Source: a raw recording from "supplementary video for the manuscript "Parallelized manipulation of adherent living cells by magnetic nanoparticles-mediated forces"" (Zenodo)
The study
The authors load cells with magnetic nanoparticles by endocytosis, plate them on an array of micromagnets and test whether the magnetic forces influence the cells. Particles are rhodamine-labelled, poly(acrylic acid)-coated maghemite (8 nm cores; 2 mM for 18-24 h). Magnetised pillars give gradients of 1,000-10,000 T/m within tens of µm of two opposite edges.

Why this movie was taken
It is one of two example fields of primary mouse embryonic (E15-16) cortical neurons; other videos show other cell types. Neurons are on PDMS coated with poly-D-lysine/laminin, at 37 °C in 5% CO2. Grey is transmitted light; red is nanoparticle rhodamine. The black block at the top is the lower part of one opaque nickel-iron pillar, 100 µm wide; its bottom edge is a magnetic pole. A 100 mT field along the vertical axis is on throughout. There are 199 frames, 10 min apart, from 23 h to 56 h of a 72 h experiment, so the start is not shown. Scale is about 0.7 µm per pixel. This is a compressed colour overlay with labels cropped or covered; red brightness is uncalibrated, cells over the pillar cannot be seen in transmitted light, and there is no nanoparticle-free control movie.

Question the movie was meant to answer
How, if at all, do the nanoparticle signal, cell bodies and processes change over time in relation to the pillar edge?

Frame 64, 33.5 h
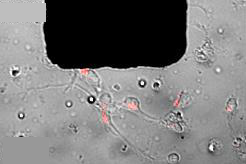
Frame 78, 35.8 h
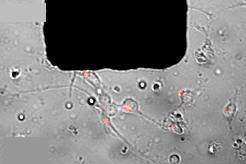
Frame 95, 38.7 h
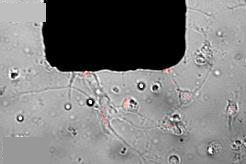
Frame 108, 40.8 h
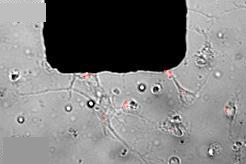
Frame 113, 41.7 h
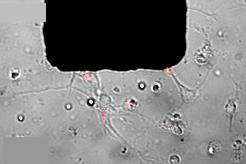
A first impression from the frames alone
Loaded organelles reach the pole within one 10 min step, before any clear process, and a sturdy shaft then forms along the same line. Seen: at 38.2 h the rhodamine is at the soma. At 38.3 h a bright spot sits on the pole about 19 µm away. A faint thread follows, becomes a distinct shaft by 39.3 h and is thick by 40.8 h. Established: growth cones normally lead and cargo follows, and force on membrane can pull thin tethers. Inference: magnetically pulled endolysosomes may draw out a membrane tube that microtubules later invade, so cargo would found a neurite instead of following one. Alternatives are fast motor transport in an unresolved filopodium that already reached the pole, or loaded debris joined to the cell by chance. The 10 min interval cannot separate these.

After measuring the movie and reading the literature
Magnet-side process forms in one loaded neuron
In one mouse neuron, particle-filled material appeared at the magnet edge about 16 µm away within a single 10-minute step, together with a barely visible thread that became a lasting process; the original paper already describes this and a short-lived first attempt at 35 h.

What cannot be tested comes first. There is no field-off or particle-free movie and no label for membrane, lysosome or microtubule, and frames are 10 min apart. Cause and mechanism are inference throughout, and the count is one neuron.

That neuron sits about 16 µm below the rounded corner of the pillar. Through frames 86-92 there is no red at that part of the pole. In frame 93 (38.3 h) a bright spot is there, and it stays to the end. The first reader thought the cargo came before any clear process. Measured only in the empty gap between cell and pole, the line is at baseline in frame 92 (-1.9), slightly deeper in frame 93 (-6.2, marginal) and -53 by frame 100. Spot and thread appear in the same frame, so the order is not resolved. The shaft then darkens and broadens a little, the soma becomes triangular, and red shifts slowly from soma to pole.

An earlier attempt was missed. In frame 73 (35.0 h) a red spot appears at nearly the same place with a thread to the same soma, and both are gone one frame later. So 2 of 2 abrupt arrivals come with a thread.

Some measurements go against a simple pull. Soma red rose, rather than fell, at frame 93, and its flicker is about 44%. Weak red at the pole without a thread occurs in six earlier frames. In S8, 0 of 2 cells show red at the pole ahead of a process: in one the process leads while visible red stays in the soma, in the other red gathers at the soma edge before a protrusion and the whole cell then moves.

A second neuron, as it rounds up and dies, gains a straight thread towards the pole between frames 83 and 84, with almost no red. Pulling is possible; a retraction strand is equally so.

I favour magnetic extraction of a thin membrane tube, later filled by the cell (about 65%). An unseen thin process with fast motor transport is the main rival (about 28%), and compression could have hidden such a process.

The source paper states the main points. Its Figure 4b caption describes the brief tube at 35 h with particles at its tip, the neurite at 38 h 10 min with the red spot touching the pole, and the thickening and 18 h persistence; the text calls it a membrane tube and gives 0.12 mm/h. That rate rests on about one sampling interval, so it is best read as a lower bound (inference). Axons started by external tension are also known. Only the dying neuron's thread is unreported in the passages read. Interest is low.

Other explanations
1. A filopodium or thin process extends first and motors carry cargo along it (about 28%). For: the cell makes other processes; a process leads in the right S8 cell; a thin line below the compression limit could be present before frame 93. Against: the gap is at baseline in frames 87-92. The 10 min interval cannot exclude it.
2. Free loaded debris caught at the pole and joined by chance (about 6%). For: soma red did not fall at frame 93; weak pole red without a thread earlier. Against: the same place twice, each time with a thread to the same soma, and later red along the shaft.
3. Artefact (about 1%). Against: it persists for more than 100 frames, other loaded bodies stay in place in frames 72-74, and residual shift is 0.5 px or less in frames 92-94.
4. Cargo crossing before any thread: not supported, since a thread is detectable in the same frame in 2 of 2 arrivals.
These are transmitted-light and red overlays with no projection or averaging known to us. Chroma blocking blurs the red by several pixels, compression can erase a faint thread, and the authors chose this field out of 22, so no frequency can be inferred.

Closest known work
Nearest: PMC7555211 (opened): the same cell, times, tip cargo, thin tube and thickening. Left over: it does not ask, in the passages read, whether cargo or process comes first within the 10 min step, and does not mention the dying neuron's thread. It also reports thin membrane tubes pulled from PC12 cells.
PMC4532915 (opened): review of tension-driven axon assembly; external pulling starts axons de novo and mobile microtubule segments are proposed to fill stretched regions; differs in that the pull is from outside the cell.
Fass & Odde 2003 (PMC1303117 as listed; not opened): neurite elicitation with surface-bound magnetic beads, by its title.
PMC5962660 (opened in passages): review of force-mediating nanoparticles in neurons; no matching event in the passages.
PMC8471295 (opened in passages): intracellular MNP pulling; no neurite tube in the passages.
PMC6334941 (abstract only): theory of solid cargo moving along membrane tethers.

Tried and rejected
Cargo mass balance: soma red flickers by about 44% and did not fall at frame 93, so no single-step transfer can be claimed. An earlier thread search that included the soma edge gave weak hits in frames 82-92 (down to -7.4); these were not seen when only the gap was measured. Thickening by FWHM showed no trend. Red around x=75 in frames 5-7 lies in the left cell's existing processes and was not counted.

